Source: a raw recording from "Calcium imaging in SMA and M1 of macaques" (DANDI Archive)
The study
The authors express the calcium indicator GCaMP6f from AAVs, mainly in projection neurons, in deep layers of the supplementary motor area (SMA) or primary motor cortex (M1) of rhesus macaques. They image through an implanted gradient-index lens with a head-mounted one-photon miniscope, at rest or during reaches to touchscreen targets for reward.

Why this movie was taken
It is one of many recordings made to compare activity between rest and reaching, and to examine synchrony and sequences. It shows SMA of awake female macaque Q, 5 years old, in a reaching session; reach times are not in the file. GCaMP6f brightens as calcium rises with firing. Left: raw fluorescence, mostly out-of-focus glow. Right: same field, band-passed dF/F above each pixel's 25th percentile in this clip, from 0 (black) to +2.3% (white); active neurons appear as bright spots, fine speckle is noise, and tissue movement can outline vessels or steady spots. The clip runs 0 to 59.7 s in 200 frames, about 0.3 s apart, each averaging 3 raw frames (10 per second), so faster changes are blurred. It is an excerpt placed around one randomly chosen event from the authors' table. Motion and bleaching were not corrected. Scale not recorded; orientation may be rotated or mirrored.

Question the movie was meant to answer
Which neurons in this field change their calcium signal during the session, when, and do any change together or in a repeated order?

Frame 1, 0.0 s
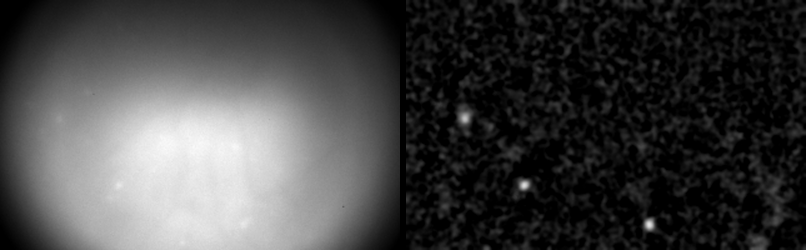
The supplementary motor area helps plan and sequence voluntary movement, and its deep-layer projection neurons carry that output toward other motor cortex, the striatum, brainstem and spinal cord. When such a neuron fires, voltage-gated channels admit calcium, which binds GCaMP6f and brightens the soma; after a burst, pumps and buffers clear the calcium over roughly a second or less, so each flash is a smoothed report of spiking. The recording asks which neurons become active while this macaque is in a reaching session, and whether they fire together or in a repeatable order.

At the start, three well-separated neurons already have calcium above their own low level: one near the lateral edge of the lit tissue (A), one further in (B) and one deepest into the bright region (C). Each coincides with a faint compact spot in the raw glow, which supports real cell bodies. Another raw spot near C shows no matching rise, so that labelled cell is probably quiet. The rest of the field is at noise level, consistent with sparse activity or sparse detectable labelling. One frame cannot tell whether A, B and C are rising, decaying or persistently active, and uncorrected bleaching could inflate early values, so their co-activity is not yet evidence of synchrony.

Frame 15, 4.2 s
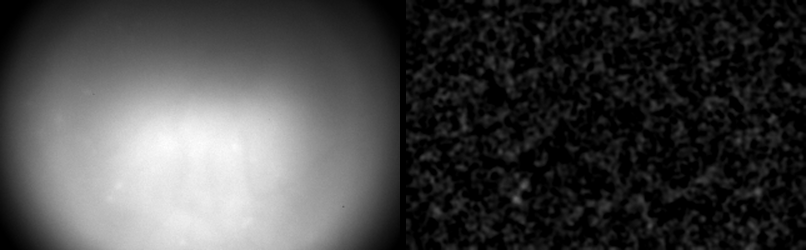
Neurons A, B and C are returning toward low calcium together. All three are still bright at 0.6 s and have dimmed by 1.5 s. A is near noise by 3.9 s, C stays barely above it until then, and B leaves a faint trace at 4.2 s. This answers the opening uncertainty: the three were at or past a peak, and none clearly rises again. Each signal takes roughly 1.5 to 2 s to halve, against a few tenths of a second for GCaMP6f after five spikes in hippocampal dendrites (PMC5138832), so firing probably tapered off while pumps and buffers cleared the load, although slow clearance in these cells is also possible.

A fourth labelled soma, further into the bright tissue, is faintly above noise until about 0.9 s and fades with them. The shared decline fits a common input ending, but the onsets preceded the clip, so synchrony is unproven. Bleaching is an unlikely cause, because the background glow does not fall; a small focus change is harder to exclude.

Beside B, a second labelled cell (D) shows a weak signal from about 0.9 s and now roughly matches B. It is probably slightly active, or simply less suppressed by the filter as B fades.

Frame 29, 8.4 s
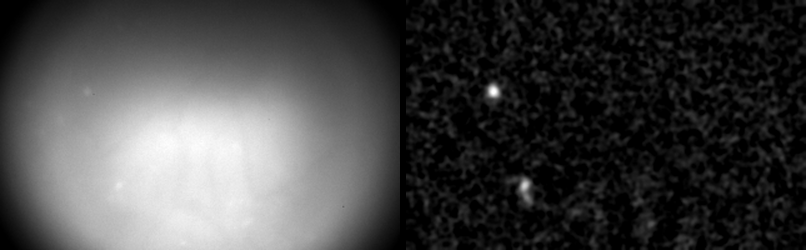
Neuron B and a previously quiet neuron (E), outward of and well away from it, fire abruptly and almost together. Both are near noise at 7.8 s; by 8.1 s B is already at its peak while E is only half-way up, and E is near the top of the display range at 8.4 s as B begins to fall. Such fast rises from compact spots over raw somata fit brief bursts opening voltage-gated calcium channels.

C brightens faintly at 8.4 s at its own position, as a second weak return after a compact flicker near 5.1 s; A does not join. Shared input to B, E and perhaps C is possible, but one coincidence cannot establish synchrony, and B and E do not peak in the same sample.

The patch around B and D behaves differently. D keeps a low, steady signal, and the patch swells from 6.6 s, peaks at 6.9 s and is clearly weaker by 7.8 s, before B brightens. This peak lies below B and slightly inward of D, and a tail remains nearby at 8.4 s, while D itself has faded. A third, poorly focused neuron may contribute, although small tissue shifts could also distort this patch. They would not readily explain E's isolated flash.

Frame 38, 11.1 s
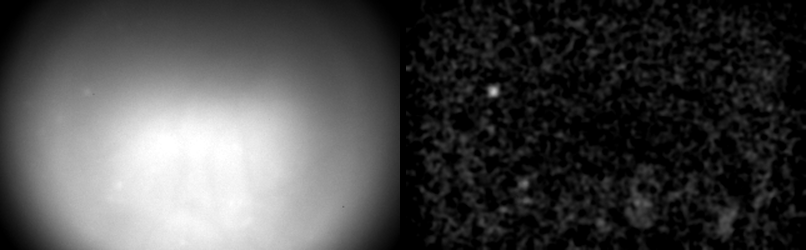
Neuron E fires again before clearing its first calcium load. Its signal falls from 8.4 to 9.3 s, is still well above noise at 9.6 s, and jumps back near the top of the display range at 9.9 s. It is fading again by 11.1 s. This fits two bursts about 1.5 s apart, or spiking that never fully stopped, with the second burst adding calcium faster than pumps and buffers remove it.

B decays through 9.9 s and then merely levels off, while the broader patch just below it swells at 10.2 s, one sample after E's second peak, and fades by 11.1 s. C stays faintly raised until about 10.8 s. E's two peaks thus have different main companions, which weakens the idea of a fixed E-B pair. The patch's second swelling favours a poorly focused third neuron there, though tissue shift remains possible.

Deeper in the bright tissue, diffuse signals emerge at 10.8 to 11.1 s, just as the glow of the whole field climbs by a few percent. Many out-of-focus cells and processes becoming active together could produce both, but blood-flow or illumination changes could too, so I would not count these patches as neurons.

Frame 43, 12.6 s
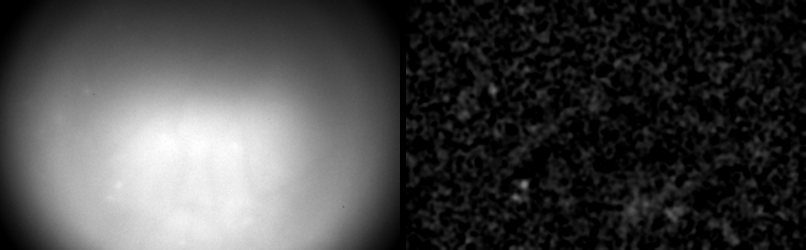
The glow of the whole field peaks at 11.4 s, about 5% above its 10.5 s level in displayed brightness, and then subsides slowly while neuron E clears its calcium. The glow changes at the dim margins as well as the centre, so a population wave in out-of-focus cells and processes is possible, but so are blood-flow or illumination changes; the local signals shown here have that background removed.

E falls from 11.1 s through 11.7 and 12.0 s without a third strong burst and is only modestly above noise at 12.6 s. It takes about 1.5 s to halve, slower than usual for a brief GCaMP6f transient, so either late spikes stretched it or this cell clears calcium slowly.

B partly recovers as E falls, brightening at 11.4 s, dipping at 11.7 s and holding a modest signal from 12.0 s. This low, uneven level suggests sparse spiking, and its opposite trend to E further weakens a fixed pairing. D reappears faintly beside B at 12.3 to 12.6 s, at its own raw spot, so weak activity is plausible, though close to the noise. The deep diffuse signals keep changing shape, which fits blurred activity from several cells, or tissue or vessel movement, better than one soma.

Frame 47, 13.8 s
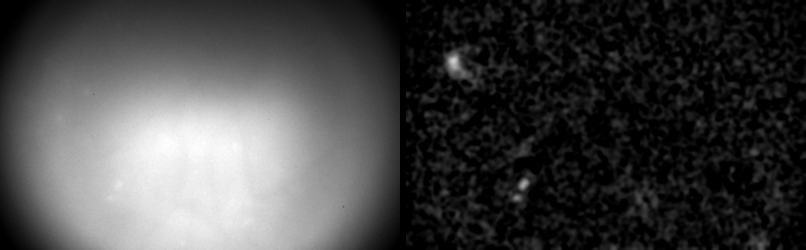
A new source, F, becomes active near the outer edge of the lit tissue. It is only a diffuse haze at 13.5 s, then clearly bright at 13.8 s. Such a rise could be a burst loading calcium into a soma, but F is broader than B, comma-shaped and lacks a clear soma in the raw glow. An out-of-focus neuron is plausible, as is local tissue movement.

B's activity strengthens before F appears: its signal climbs to a peak near 13.2 s, then eases but stays well above noise. This fits renewed spiking on top of uncleared calcium. D is distinct again by 13.5 to 13.8 s, favouring weak activity of its own. A spot on B's opposite side from D peaks at 13.5 s and smears by 13.8 s, too brief and changeable to call a neuron.

The central deep patch forms a compact core at 12.9 s that fades in place by 13.8 s, which favours a blurred cell more than before. E's last trace is gone by 13.5 s, so E does not join B's new rise.

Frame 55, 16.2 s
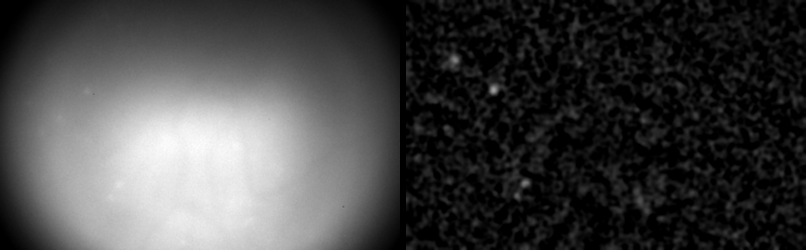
Neuron F reaches its calcium peak and then clears slowly. Its signal rounds up from the comma shape to a brighter, more compact spot at 14.1 s, then declines in place through 15.3 s and is still above noise at 16.2 s. A smooth decline lasting about two seconds at a fixed position favours a slightly out-of-focus neuron over tissue movement. A few late spikes, or several blurred processes, could be prolonging it.

A compact neuron inward of F, probably E judging by position, starts a new rise: it is at noise at 15.3 s, faint and elongated at 15.9 s, and rounder and brighter at 16.2 s. It matches a soma in the raw glow, which fits renewed spiking, weaker so far than E's earlier bursts. It starts while F is fading, so these two do not share an onset.

B drops after 14.1 s to a level similar to D, and both flicker weakly afterwards, so B's bout has largely ended. The central deep signal remains diffuse and changeable.

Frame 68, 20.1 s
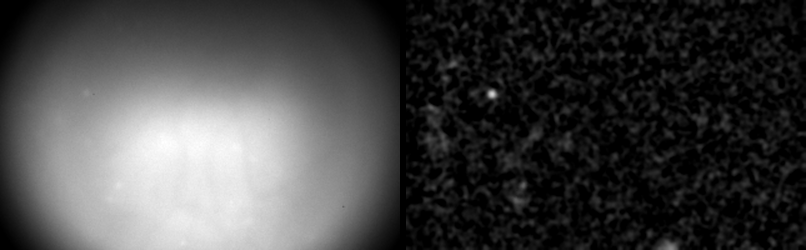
Neuron E fires its strongest burst since about 10 s. The weak rise at 16.2 s was brief, largely gone by 16.8 s and at noise at 17.4 s, but by 18.0 s E is near the top of the display range and its soma stands out in the raw glow. It stays that bright at 18.9 s and is only partly dimmed at 20.1 s, so spiking probably continued after the onset, with each burst topping up calcium that pumps had not yet cleared.

The patch below B swells at 17.1 to 17.4 s, while E is near noise, then spreads and weakens as E peaks. It also led E near 7 to 8 s, but swelled just after E's peak at 10.2 s, so no fixed order is established. B and D stay weak.

F's tail persists, weak but visible, through E's peak and only dwindles by 20.1 s, so late spiking or very slow clearance is likely there. A broad source (G) at the inner field edge jumps at 18.3 s, about one sample after E, peaks at 18.9 s and dims by 20.1 s alongside it. The raw glow brightens there too, which favours a blurred neuron active at nearly the same time; it is cut off by the edge, and E's slight drift shows the tissue does shift, so this remains uncertain.

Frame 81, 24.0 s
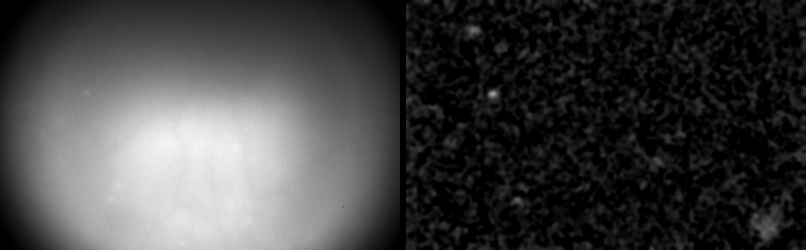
Neuron E fires another strong burst before clearing the calcium from its 18 to 20 s bout. Its signal sags slightly by 20.7 s, jumps to saturate the display at 21.3 s, then falls steadily but is still above noise at 24.0 s. The fast rise fits renewed spiking. E's signal has taken a similar 1.3 to 1.8 s to halve after each strong burst so far, so slow calcium clearance or strong buffering by the indicator in this cell explains the long tails at least as well as late spikes. E now looks like a cell that fires repeated bursts within longer bouts.

No other compact neuron clearly joins this burst: B's vicinity stays weakly active, and G goes on fading through E's peak. This argues against a field-wide synchronous event.

As E clears, a broad, grainy patch appears at the opposite outer edge by 23.1 to 23.4 s and persists. Without a clear soma, it may be blurred activity or tissue movement. At 24.0 s a smaller source emerges beyond E toward the dim edge. It lies well away from F, so it is a different source, but one frame cannot establish a burst or an order.

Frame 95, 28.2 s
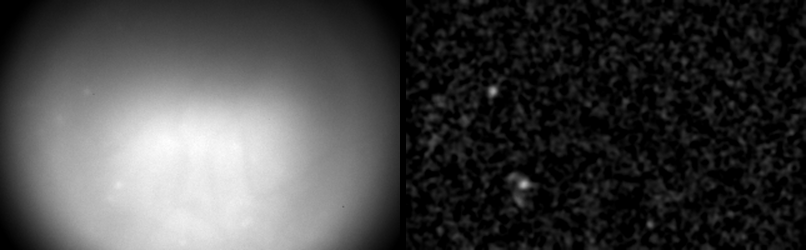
Neuron E starts another long bout before clearing its last one. Its signal jumps from modest at 24.0 s to near the top of the display range at 24.6 s, dips at 26.1 s, recovers by 26.7 s and then declines. This fits at least two bursts adding calcium faster than pumps remove it. The jump comes 3.3 s after E's last one, which itself came 3.3 s after the burst at 18.0 s.

C, at the same raw soma as at the opening, joins later. It is faint at 24.6 s, climbs over about 1.5 s to a peak near 26.1 s, close to its brightness at the start, and is nearly cleared by 28.2 s. The two overlap, but their onsets and peaks differ, so shared drive is possible without tight synchrony. A gives at most a faint flicker near 26.7 s.

B jumps at 28.2 s as E fades, and its soma brightens in the raw glow too, so renewed firing is the likeliest cause; the crescent around B suggests that blur or a small shift also contributes, while D hardly changes.

The source beyond E at 24.0 s dwindles by 24.6 s, so it was brief. The far-edge patch also fades.

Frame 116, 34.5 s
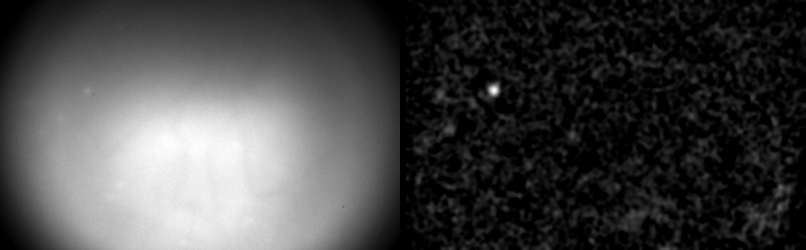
Neurons B and E are mostly active at different times, but overlap once. E finishes clearing its calcium by 30.3 s and stays at noise through 32.4 s, showing that its long bouts are separated by silence. B declines to a weak level by 29.4 s, jumps abruptly at 31.8 s and is still well above noise when E starts at 32.7 s; E peaks at 33.0 s as B falls, and B is nearly gone by 33.6 s. E then sags and jumps again at 34.5 s, so it fires two bursts about 1.5 s apart. B's onset leads E's by about 0.9 s here, whereas at 8.1 s they rose in the same sample and at 28.2 s B rose while E was fading, so shared drive is possible but no fixed order follows.

D outshines B at 31.2 s as a compact spot over its own raw soma, supporting weak activity of its own, and falls away with B by 33.9 s. C lingers weakly until about 30.3 s. The source beyond E toward the dim edge, last seen at 24.0 s, returns weakly at 32.1 to 33.0 s, which favours a blurred neuron.

As B disappears its raw spot softens, and grainy patches return at the opposite edge, as near 23.4 s. A focus or tissue shift may therefore hasten B's loss, though E's strong, compact rise favours firing.

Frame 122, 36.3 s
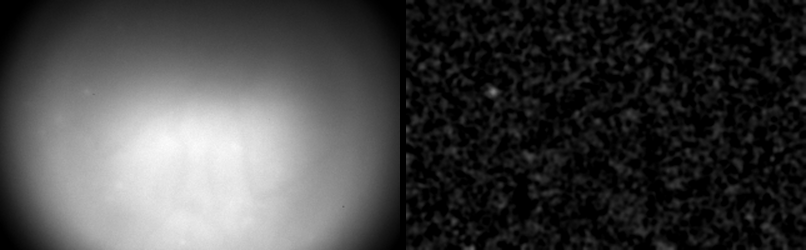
Neuron E is clearing calcium without a visible new burst. Its signal stays near its peak at 34.8 s, declines from 35.1 s and is still modestly above noise at 36.3 s. This fall at one soma fits firing that stops or tapers while pumps and buffers remove the load. E is not yet back at baseline, so this could be the end of a bout or another gap between bursts.

No other neuron clearly takes over: the vicinity of B and D drops to noise, and both cell bodies also dim in the raw glow while labelled somata elsewhere hold steady. That fits a joint fall in activity in this small neighbourhood, though a local focus change could do the same. E's activity again looks largely independent of these neighbours.

The opposite-edge patch brightens and shifts through 35.1 s, then is weak by 35.7 s while E is still clearly active. Its changing outline still favours tissue movement or blurred activity, and its different time course argues against its sharing E's drive.

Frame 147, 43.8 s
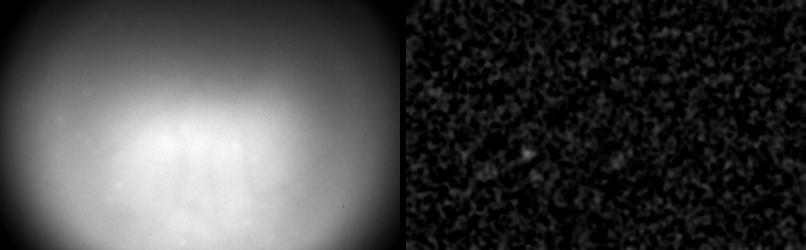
Neuron E fires again before clearing its calcium, so its bout continues. It jumps at 36.6 s, peaks at 36.9 s, is clearly weaker by 38.7 s, small at 40.2 s and near noise by 41.4 s, falling without a second burst.

This time A joins, at its own soma once the slight drift shared with E is allowed for. It is at noise at 36.3 s, emerges at 36.9 to 37.5 s, holds a low plateau to about 40 s, fades by 41.4 s, returns weakly at 42.6 s and is gone by 43.8 s. The plateau fits sustained low-rate spiking, whereas E's course looks more like one burst. A starts within about a second after E, so shared input is possible, but one overlap shows neither order nor tight synchrony.

A compact spot outward of B flashes at 39.0 s and is almost gone at 39.3 s, with a matching flash in the raw glow. A brief burst in a cell otherwise too dim to see is plausible, but one sample cannot prove it. C returns weakly near 38.1 s and from 40.5 to 42.0 s. B and D stay silent.

A more lateral spot, over a steady labelled soma, is faint from 37.5 to 39.6 s while E and A are displaced, so movement may create it. At 43.8 s a weak signal appears on B's opposite side from D, where one flickered at 13.5 s.

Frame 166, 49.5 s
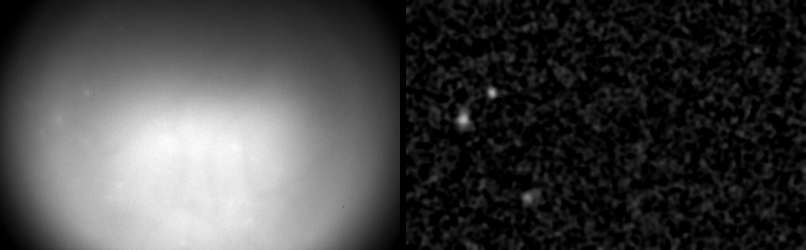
Neuron E fires a strong burst after several quiet seconds, and neuron A builds up more slowly beside it. E is at noise at 46.8 s, jumps at 47.4 s to near the top of the display range by 47.7 s, is still bright at 48.6 s and clearly dimmer at 49.5 s, which fits abrupt calcium entry followed by pumping and buffering. A is faint at 47.7 s but brightens through 49.5 s as E clears, so sustained or increasing spiking is more likely than a single burst. Both match raw somata.

This is the second overlap in which E's stronger phase comes first. Shared input with different firing patterns is plausible, but E's many bouts without A argue against a fixed pair.

The patch below B swells at 44.7 s and again at 45.6 s, fades by 46.8 s and returns weakly by 49.5 s, consistent with a blurred neuron active on its own schedule. The deeper signal seen at 43.8 s does not persist. A thin streak at the opposite edge at 47.7 s suggests brief tissue or vessel movement, which would not explain E's compact flash.

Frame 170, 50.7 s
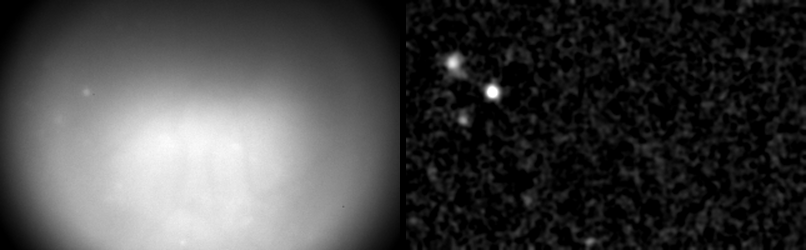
Neuron E fires a new burst on top of calcium it had not finished clearing. Its signal eases slightly from 49.5 to 50.1 s, saturates the display by 50.4 s and is broader still at 50.7 s, while its raw soma becomes conspicuous. This abrupt rise, 3 s after the last, fits renewed spiking that may still be going on.

F rises with E at its earlier position: a faint haze at 50.1 s, one sample before E's jump, diffuse at 50.4 s, then a brighter core with a tail at 50.7 s. It repeats the haze-to-comma progression seen near 13.8 s, which favours a blurred neuron, perhaps with a process, over random tissue movement. Shared input to E and F is plausible, but F's earlier bout began while E was quiet, so the pairing is not fixed.

A declines through E's jump, so whatever drives E's burst does not immediately raise A's firing. The patch below B also fades, while a faint signal at a deep labelled soma from 50.4 s is too weak to interpret yet.

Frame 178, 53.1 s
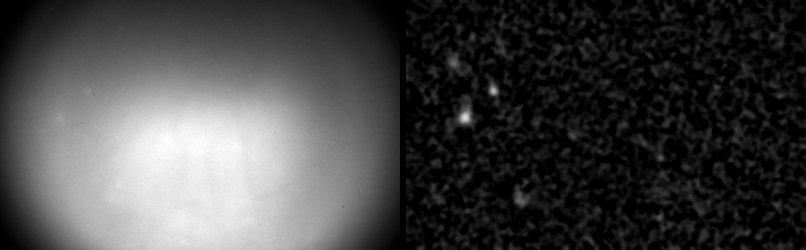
Neuron A resumes a slow climb as E clears its latest burst. A is modest at 51.0 s, climbs from 51.3 s and outshines E by 53.1 s, when its raw soma is also conspicuous. This gradual build-up over nearly two seconds fits sustained spiking that adds calcium faster than pumps remove it. E stays saturated until about 51.3 s, then falls smoothly with no sign of a new burst, halving in about 1.4 s, as after its earlier bursts, and is still clearly above noise at 53.1 s.

This again puts A's build-up after E's strongest phase, as at 47.7 to 49.5 s. Lagged shared input or a slower response in A is plausible, but E's many bouts without A argue against a fixed sequence.

F begins fading by 51.0 s, while E is still saturated, and leaves a faint haze, so their near-common onset did not lead to matched activity. Near B and D, both long quiet, a weak hook-shaped signal appears by 53.1 s, and their raw cell bodies brighten a little from about 52 s. E and A shift slightly then, so tissue movement could contribute.

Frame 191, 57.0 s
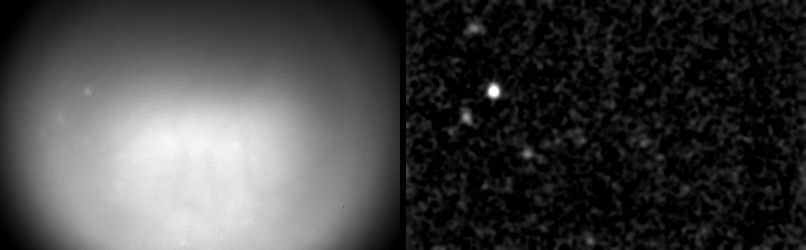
Neuron E restarts strong firing while A holds a plateau and then eases. E jumps from a partly cleared level at 53.1 s to saturate the display at 53.7 to 54.0 s, sags by 55.2 s, partly recovers at 55.8 s, and jumps again at 56.7 s to be brightest at 57.0 s, when its raw soma stands out. This fits repeated bursts reloading calcium before pumps can clear it; the strong jumps again fall 3 s apart. A stays near its peak until about 56 s and only then falls, still well above noise at 57.0 s. That is far too long for one brief burst, so continued spiking is likely.

E's new burst follows A's peak, whereas E led in their earlier overlaps. Their active periods overlap, but this argues further against a fixed E-then-A order.

The hook near B and D weakens by 54.6 s. A deep labelled soma, the one faintly raised at the opening, shows a weak, diffuse rise at 55.8 to 56.4 s. The diffuse source beyond F, seen before at 24 and 32 to 33 s, returns at 55.5 s and is clearer at 57.0 s; a blurred neuron is increasingly plausible. A weak spot inward of A appears at 57.0 s, where brief flickers occurred at 13.5 and 43.8 s.

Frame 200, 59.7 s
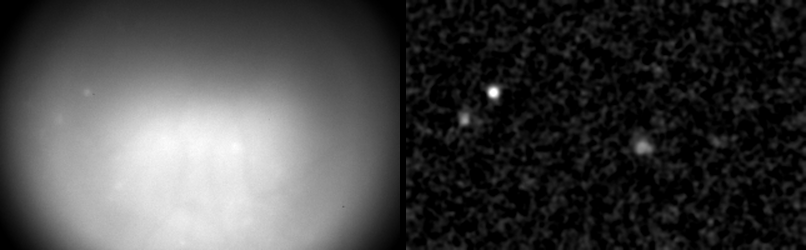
A deep labelled neuron (I) fires abruptly as the clip ends. It lies well away from C, over its own soma in the raw glow, and gave only a weak, diffuse rise near 56 s. It is close to noise at 58.8 s, clearly bright at 59.4 s and broader but no brighter at 59.7 s. This fits a brief burst of calcium entry, although its changing outline suggests some blur or tissue movement, and its decay falls outside the clip.

E stays strongly active, dipping at 58.8 s and rebounding by 59.1 s, so renewed spiking probably keeps reloading its calcium. I brightens one sample after that rebound, but it stayed dark through almost all of E's earlier bursts, so no fixed timing is established. A levels off at a modest signal with a small rise at 59.4 s, consistent with sustained low-rate firing. B returns weakly at its own soma from 57.6 to 59.1 s.

The diffuse source toward the dim edge and the spot inward of A fade over 57.3 to 57.9 s, so neither supports a long bout. Across the clip, E's repeated bouts have changing companions, with no reliable sequence.

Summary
Deep-layer SMA projection neurons carry movement-related signals to other motor centres. Firing lets calcium in, GCaMP6f reports it, and pumps and buffers then clear it. Here activity was sparse and mostly neuron-specific. A, B and C began elevated and declined together by about 4 s. E then dominated, firing repeated bouts from 8.1 s, with quiet gaps near 13.5–15.6, 30–32 and 41–47 s, and was strongly active from 47.4 s to the end. B flickered, with stronger episodes near 8, 13, 28 and 32 s. C returned faintly near 8–11 s, almost at its opening brightness at 26 s, and weakly near 41 s. A was nearly silent from 4 to 37 s and active again afterwards. A separate deep neuron, I, fired at 59.4 s.

The whole field's glow rose by about 5% in displayed brightness around 11 s and subsided over a few seconds. This could be activity in many out-of-focus cells, blood flow or illumination. F, the patch below B, and other diffuse signals may be blurred neurons or tissue movement; somata drift visibly, by less than their own width.

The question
The movie answers this partly. It identifies active neurons and approximate times clearly: A, B and C at 0 s; E repeatedly from 8.1 s; B at 8.1, 28.2 and 31.8 s; C at 26 s; A at about 37–41 s and from 47.7 s; and I at 59.4–59.7 s. D's activity is weak, F's identity is uncertain, and a spot near B flashed only once, at 39.0 s.

Some neurons overlap, notably A, B and C at the start, B and E at 8.1 and 32.7 s, E and F at 50.4 s, and E with A at 37.5, 49.5 and 59.7 s. None of these pairings is fixed: E has many bouts without A or B. Their order also changes: E leads A near 47.7 s, but rebursts after A's peak at 53.7 s. I found no reliable repeated order. One minute, 0.3 s sampling and no reach times cannot exclude one, or link activity to reaching.

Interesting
1. *Different firing patterns.* E jumps and reloads, halving in about 1.3–1.8 s after most strong bursts, whereas A builds over seconds and holds a plateau (51–56 s). This could reflect different inputs, intrinsic properties or indicator levels. E's strong jumps were 3.0–3.3 s apart in two runs (18.0–24.6 and 47.4–56.7 s), but not elsewhere; a link to trial timing is a guess. I am moderately sure of the difference in pattern, not its cause. Full-rate deconvolution, ideally with electrical recording, and alignment to trial times could test this.

2. *A's changing participation.* A is active at the start, shows at most faint flickers for about half a minute, then repeatedly overlaps E. It might join only in some task states. The silence and return are fairly clear; the link to behaviour is a guess. Aligning many trials to cues, reaches and reward, with time-shuffled controls, would test it.

3. *Neighbours that partly share activity.* B and D peak at different moments, and the patch below B swells alone at 6.9 and 44.7 s. Yet B and D both fall quiet from about 35 to 51 s, and their raw somata dim while others do not. Adjacent cells may combine a shared slow drive with their own inputs. I have low to moderate confidence, because blur, movement and local focus mix their signals. Motion correction with source separation, or two-photon imaging, could resolve them.

